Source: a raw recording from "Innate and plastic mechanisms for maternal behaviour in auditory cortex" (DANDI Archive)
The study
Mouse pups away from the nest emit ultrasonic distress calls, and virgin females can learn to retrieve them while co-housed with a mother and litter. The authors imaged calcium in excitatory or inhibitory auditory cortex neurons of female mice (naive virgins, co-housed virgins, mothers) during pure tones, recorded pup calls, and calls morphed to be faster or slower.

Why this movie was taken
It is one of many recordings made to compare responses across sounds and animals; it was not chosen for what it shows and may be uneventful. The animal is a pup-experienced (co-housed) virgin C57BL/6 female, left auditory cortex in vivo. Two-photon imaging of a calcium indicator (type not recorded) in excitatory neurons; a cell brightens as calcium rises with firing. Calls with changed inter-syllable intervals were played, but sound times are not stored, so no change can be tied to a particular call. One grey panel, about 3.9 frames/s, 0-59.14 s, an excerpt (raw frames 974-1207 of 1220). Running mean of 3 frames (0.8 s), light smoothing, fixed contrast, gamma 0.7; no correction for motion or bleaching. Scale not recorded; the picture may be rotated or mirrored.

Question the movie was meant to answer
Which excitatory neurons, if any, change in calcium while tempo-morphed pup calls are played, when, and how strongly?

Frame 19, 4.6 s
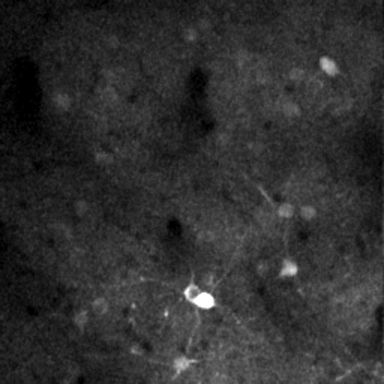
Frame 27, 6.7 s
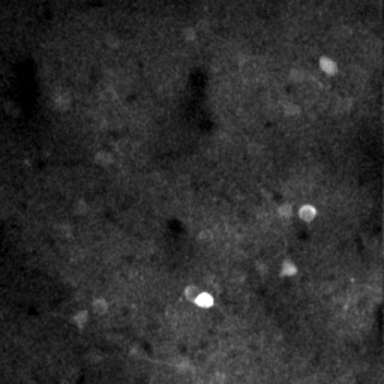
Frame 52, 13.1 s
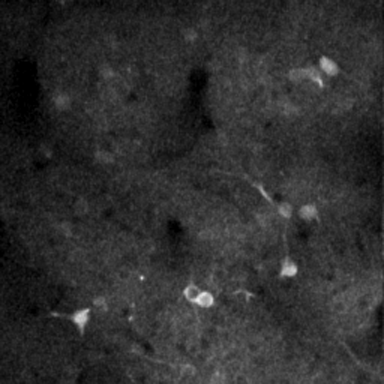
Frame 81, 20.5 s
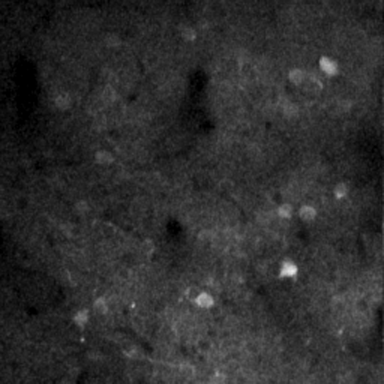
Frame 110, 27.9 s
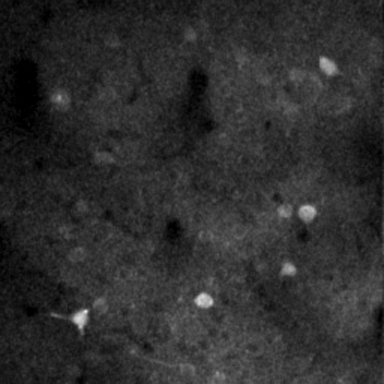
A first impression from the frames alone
A probable distal dendrite of the angular cell lights independently of how bright its soma is. Seen: the process beyond the dimmer round cell lights at 4.6-4.9 s, very strongly at 13.1-13.3 s, and weakly near 35.3 s, each time with the angular cell's ascending process at least faintly visible. At 13.1 s the distal stretch is brighter than the proximal one while the soma is only moderately bright. At 16.9, 20.2 and 21.8 s the soma is as bright or brighter and the ascending process shows, but the distal stretch is not evident. Inference: the two stretches may be one apical dendrite passing the dimmer round cell, with calcium events that sometimes engage the distal part out of proportion to the soma. Known: pyramidal apical dendrites can generate local calcium spikes. Alternatives: the distal stretch belongs to another neuron, or small depth changes bring it into the plane.

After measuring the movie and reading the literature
Flashing branch may not belong to nearby cell
A thin nerve-cell branch stayed dark in 15 of the 20 moments when the nearby cell and its rising process lit up, but these recordings cannot show whether it is a selective part of that cell or a branch of another cell that sometimes fires with it.

The decisive test, a z-stack showing whether the two stretches are one cell, cannot be run. What follows is activity evidence from one field of one mouse, in three 59-second excerpts.

An angular neuron sends a process up to a dim round cell, and a brighter stretch continues on the far side. The first reader saw the far stretch light out of proportion to the soma. That is confirmed. In the main movie it has three events, 3.9-7.9 robust SD above its median, whereas larger somatic rises at frames 62, 67 and 78 light the near process without it. Over three movies I counted 32 somatic events. The near process lit in 20, and the far stretch lit in 5 of those 20, was dark in 14 and borderline in one. Lateral motion does not explain this; axial motion was not measured, and the round cell brightened by 4-8% at the main events.

Who owns the far stretch is open. For another neuron: the far stretch fails even for some of the largest somatic rises, soma-seeded maps stop at the round cell in all three movies, and another cell about 120 pixels away tracks it better than the angular cell does. Once that cell is accounted for, the coupling to soma and near process is indistinguishable from zero.

Against: my first trace of the near process missed an event visible by eye, and correcting it strengthened the link. Five of seven far-stretch events have the near process lit, all seven have some somatic rise, and their correlation is significant in all three movies (0.36, 0.25, 0.49). A faint thread seems to join the pieces at frames 51-54. Conditioning on a co-active neighbour could also remove genuine coupling. Dendritic events nearly always with the soma, with many somatic events failing to reach the dendrite, is what PMC6974354 reports within identified neurons.

I therefore put a separate neuron at about 0.55 and one dendrite with failing back-propagation or local distal events at about 0.35. Mechanism and sound drive are untested. The running mean and excerpting could not create the effect, but they hide onset order; a single plane can create false continuity.

The source paper could not be opened, and the record mentions no dendritic analysis. Branch-specific failure (PMC8979587) and single-branch events in auditory cortex (PMC9233502) are already published, so little is left as new: at most one more example with unproven anatomy.

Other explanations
1. One dendrite of the angular cell with failing back-propagation or local distal events: about 0.35. For: 5 of 7 distal events with proximal lit, 7 of 7 with some soma rise, significant coupling in 3 of 3 movies, faint thread, alignment. Against: distal not lit in 15 of 20 proximal-lit events; 2 of 7 distal events without proximal; seeded maps stop at the round cell; loss of coupling after conditioning on another cell.
2. Dendrite of the round cell (counted inside the separate-neuron 0.55; about 0.05 alone). For: its upper-left rim correlates in main and 605 (0.37, 0.37) and its centre in 605 (0.35) and 610 (0.20). Against: rim -0.00 in 610, upper-right rim -0.04/0.01/0.04, no clear soma transient.
3. Dendrite of the (188,290) cell (inside the 0.55; about 0.05 alone). For: best correlation in all three movies. Against: no visible continuity over about 120 px, and events without distal response (610 frame 190, prominence 5169, distal +98; 605 frame 62, 7196, +157).
4. Axial or lateral motion or focus: about 0.07. Against: events at low lateral shift, none at the largest shifts. For: round cell brightens 3.7-8.3% at main events; axial position was never measured.
5. Noise, clipping or display: about 0.03; main events 3.9-7.9 SD, negligible clipping in main.

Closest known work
Nearest: PMC6974354 (opened, passages). Mouse V1 layer 5: almost all tuft events were visible in the soma, while about 40% of somatic events attenuated towards the tuft. Same: asymmetric coupling (here 7 of 7 distal events with some soma rise, but distal not lit in 15 of 20 events with lit proximal). Differs: they followed identified neurons and compartments; here continuity is unproven, the cell type and layer unknown.
PMC6821494 (opened, passages): motor cortex; most dendritic transients coincide with global events. Compatible with 5 of 7; does not favour distal-only events.
PMC8979587 (opened, passages): back-propagating spikes fail to evoke calcium in some layer 2/3 branches; the mechanism rival 1 would need. Differs: patch-clamp in filled cells.
PMC9233502 (opened, passages): auditory cortex layer 2/3 tuft events occasionally confined to one branch; dendrites were followed to the soma with z-stacks, the missing control.
PMC8815790 (abstract only): neighbouring sources contaminate calcium traces.
Left as new: nothing general; at most one more example, in one field of one mouse.

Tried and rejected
- First proximal line trace: failed the visible positive case at 610 frame 163; replaced by a row-by-row ridge. Corrected proximal-soma difference correlation 0.81/0.86/0.82, against 0.35/0.56/0.35. The correction strengthened the distal-proximal coupling, against my reading.
- Earlier claim of "double dissociation": narrowed. The distal-without-proximal half rests on 2 of 7 events (main 135, 610 126), both with a soma rise (+649, +1944).
- First mean-image display of the two extra movies was corrupted; redone.
- Specificity of the conditioning: four other cells tried; they did not remove the coupling in all three movies.
- The round cell and the (188,290) cell as parents: unproven and not favoured.
- DATA HANDLING: 3-frame running mean (0.8 s) and excerpting cannot create the distal brightening or the failures, but hide onset order and brief events and leave most raw frames unseen (234 of 1220 in main). A single optical plane can create apparent continuity, and axial movement could vary brightness. Gamma was inverted before measurement. No multi-plane projection was used.

